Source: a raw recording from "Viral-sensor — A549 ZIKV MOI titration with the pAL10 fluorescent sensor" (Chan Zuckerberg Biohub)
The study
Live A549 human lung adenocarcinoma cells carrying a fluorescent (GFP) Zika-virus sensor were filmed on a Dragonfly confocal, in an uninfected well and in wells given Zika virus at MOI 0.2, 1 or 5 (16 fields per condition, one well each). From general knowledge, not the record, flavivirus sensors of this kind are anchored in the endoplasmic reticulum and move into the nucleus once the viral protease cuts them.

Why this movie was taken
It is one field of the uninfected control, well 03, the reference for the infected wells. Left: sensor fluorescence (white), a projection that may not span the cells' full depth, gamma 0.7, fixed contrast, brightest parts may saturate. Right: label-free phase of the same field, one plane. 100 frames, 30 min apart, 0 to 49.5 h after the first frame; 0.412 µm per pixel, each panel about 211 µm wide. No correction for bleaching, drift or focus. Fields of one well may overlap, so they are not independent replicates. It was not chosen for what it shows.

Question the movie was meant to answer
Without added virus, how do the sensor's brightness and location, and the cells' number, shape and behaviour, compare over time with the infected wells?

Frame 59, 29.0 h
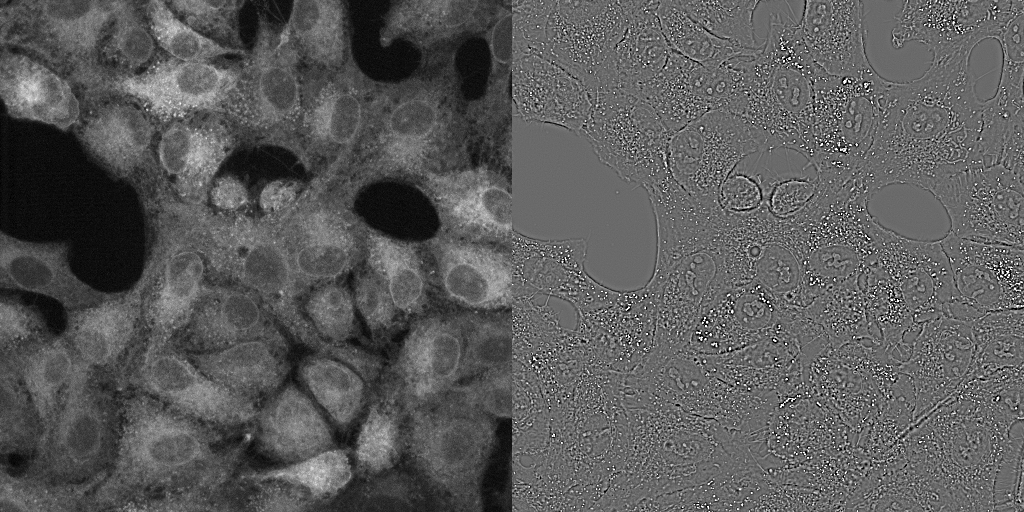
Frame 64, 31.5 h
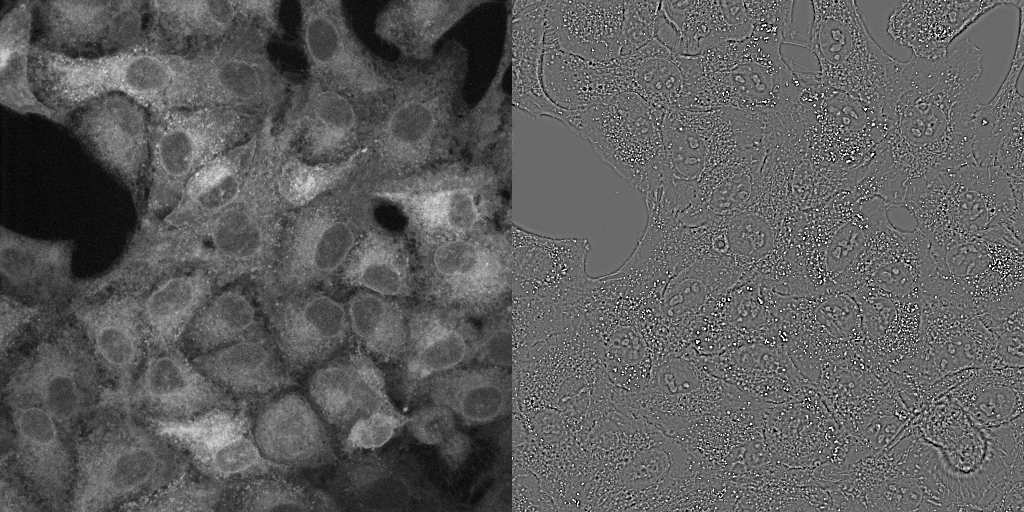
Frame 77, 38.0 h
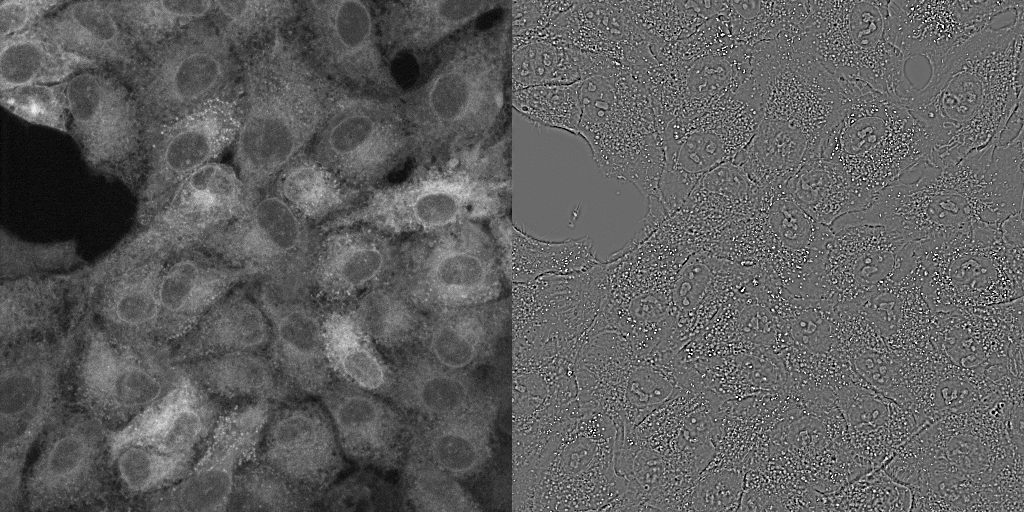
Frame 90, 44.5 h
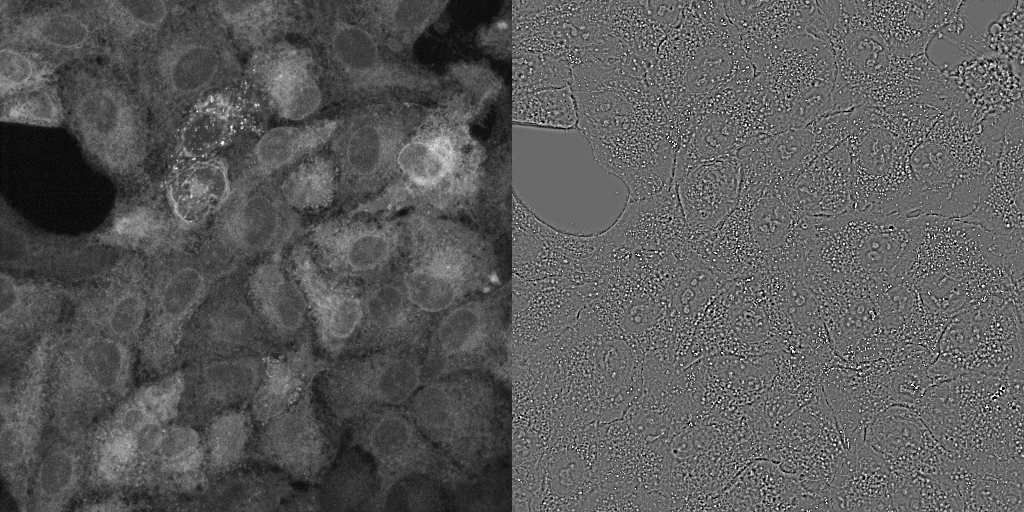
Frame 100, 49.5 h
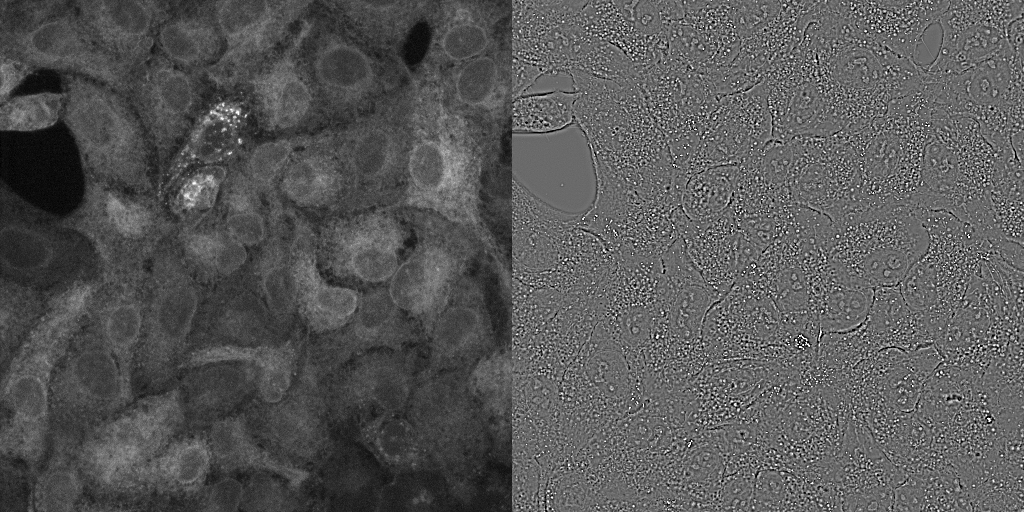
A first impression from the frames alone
One uninfected cell gradually converts its lacy ER sensor into bright discrete puncta around a still-dark nucleus. From about 40.5 h the cell's sensor gathers into brighter and brighter puncta, and by 44.5-48 h the cytoplasm between them looks darker than in its neighbours. It was already somewhat granular at 36.5-38 h, so the process is slow. Depletion of the network as puncta brighten suggests redistribution of the sensor rather than new synthesis alone. ER-phagy, sensor aggregation or ER fragmentation could each do this (inference). GFP dims in acidic lysosomes, so bright puncta would favour non-acidic aggregates, ER fragments or early autophagosomes over mature lysosomes, unless the fluorophore is acid-tolerant. It matters because a spot or intensity classifier could score this control cell as positive.

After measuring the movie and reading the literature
Uninfected cell's ER sensor collects into bright dots
In one unexposed lung-cancer cell, a virus sensor normally spread through the endoplasmic reticulum gathered over about eight hours into bright dots while the network around them dimmed modestly; milder dots of this kind come and go in another control field, and the cause was not tested.

The missing tests come first: without an ER, LC3 or LAMP1 marker, a pH test or z-stacks, the compartment and cause cannot be decided. What follows is one cell of one uninfected well.

The sensor in these A549 cells normally draws the ER as a fine lace with a nuclear rim. One cell loses that pattern. It is faintly granular by f63-80, and from f82 its granules brighten and coarsen until they dominate the perinuclear cytoplasm at f94-100. Puncta rise from 2-3% to about 10% of perinuclear fluorescence, or 11-14% on the denser side. With the same measure, 0 of 36 other positions in that field and 0 of 40 in three other control fields exceed 7%. Their number does not rise.

The network between the dots dims by roughly 15-25% relative to the field, more at the periphery. This only partly supports redistribution: the dots recover about a third to a half of the network loss, mean signal falls 5-10%, and the fall begins before the dots peak. Loss, acid dimming or a change in thickness under a partial projection could supply the rest. The nucleus falls from about 0.97 to 0.75 of the field but ends ordinary; many other dark blobs are darker. In the MOI 1 and MOI 5 movies, responding cells instead have bright, filled nuclei. A nuclear readout should therefore not misread this cell, though a crude spot threshold might; no classifier was run.

Milder dots are not unique. In 1 of 3 other control fields, two punctate episodes reach 2-6% and keep a bright network and nucleus. One fades over f76-88, before a cell at that place rounds up at f90. At f86-90 the target overlaps the stronger of these; only later is it extreme.

My best explanation, at 45%, is concentration of an overexpressed membrane reporter into ER-derived or endolysosomal bodies, a stronger form of ordinary turnover. The main rival, at 30%, is a stressed cell whose ER is fragmenting: the touching lower cell collapses its sensor from f89 and has coarse vacuoles. By eye, the two are not sisters. Field sharpness falls slightly, and centre jitter does not remove the effect, so focus or tracking is unlikely to make the dots.

No source paper comes with the record. The nearest papers that I opened show GFP-tagged emerin in lysosomal puncta and ER condensates of Akita; Zika and dengue reporter passages describe mock cells only as lacking nuclear translocation. What is left as new is a time course in one control cell: a caution for scoring, and a new case of a known kind.

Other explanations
1. Stress or early dying, with ER fragmentation and retraction, about 30%. For: network loss is mostly peripheral and early, the cell narrows at f98-100, and the touching lower cell collapses its sensor from f89 with coarse phase vacuoles. Against: nuclear outline, nucleoli and borders persist in phase at f94-98, with no blebbing or detachment by f100, when the movie ends.
2. Protein aggregation without membrane change, about 12%. For: compact brightening dots of non-increasing number. Against: similar dots fade elsewhere, possibly another process.
3. Projection, focus, overlying debris or saturation, about 8%. The projection may omit part of the depth, so thinning or moving of the cell could cause part of the network and nuclear fall. It is unlikely to make the dots: they start as granules in the cell, follow it for 18 frames, do not appear in neighbours, survive centre jitter, and field sharpness falls slightly rather than rises. No averaging over cells or times was used for the finding.
4. Stray infection or protease cleavage, about 5%. Against: responding cells in infected wells have bright, filled nuclei; this nucleus falls to an ordinary level. A non-cleaving or very early infection is not excluded.
Lineage: the lower cell appears to come from the division at f57-59, when the upper cell was already an interphase neighbour (by eye), so a shared last division is unlikely. Local contact or shared stress remain open.

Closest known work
Nearest for mechanism: PMC12393879 (opened at passages). GFP-tagged emerin, an inner nuclear membrane protein, goes to lysosomes and accumulates in lysosomal puncta with bafilomycin in U2OS. Same: GFP membrane protein of the ER/nuclear envelope in puncta. Differs: another protein, drug block, no spontaneous single-cell course.
PMC8486381 (opened at passages): Akita-sfGFP forms small mobile ER puncta in untreated U2OS cells and large ones when ER-phagy fails; about 15% of control cells had large puncta. Differs: misfolded cargo, markers and perturbations.
PMC7744050 (opened at passages): constitutive ER-phagy of excess GFP membrane proteins in growing yeast. Differs: organism.
Nearest for system: PMC5850402 (opened at passages), ZIKV NLS-GFP cleavable reporter in A549 with mock live imaging; cytoplasmic signal and no nuclear translocation in mock. Passages seen describe no puncta; movies not viewed.
PMC9640912 (opened at passages), FlavER reporter in U2OS with a 20 h mock movie; passages seen mention no mock puncta.
PMC2668765 (title and opening only): reversible ER fission in neurons.
Left as new: only a time course, in one uninfected cell, of puncta brightening with partial network loss for this kind of sensor.

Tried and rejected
- Puncta count per window as a classifier: failed to single out the target, because granules are common.
- Puncta-share windows: the top three main-movie windows are on the target (f92-100), but the next two lie on or towards the altered lower cell. One other4 window reaches 0.114, higher than all target windows but the first; it includes a cell with bright edge material and was not clean puncta. In the infected movies windows reach 0.099 and 0.094.
- First comparison with control puncta cells used half an annulus for the target and a full one for controls, which was unfair. Redone with the same shapes: target 9.8-10.4% full and 11-14% best half at f94-98; control episode A 3.9-6.4% and 4.8-7.8%, B 2.1-4.4% and 2.6-5.3%. The difference holds, but at f86-90 target (5.8-6.7% full) and A overlap.
- Full conservation of sensor: not supported.
- An exceptionally dark nucleus: not supported.
- Phase correlation: null, and no positive control was run.
- A run that gave no output was repeated as a check.
- Whole-cell integrated signal was not measured because cell borders cannot be drawn in the confluent layer.

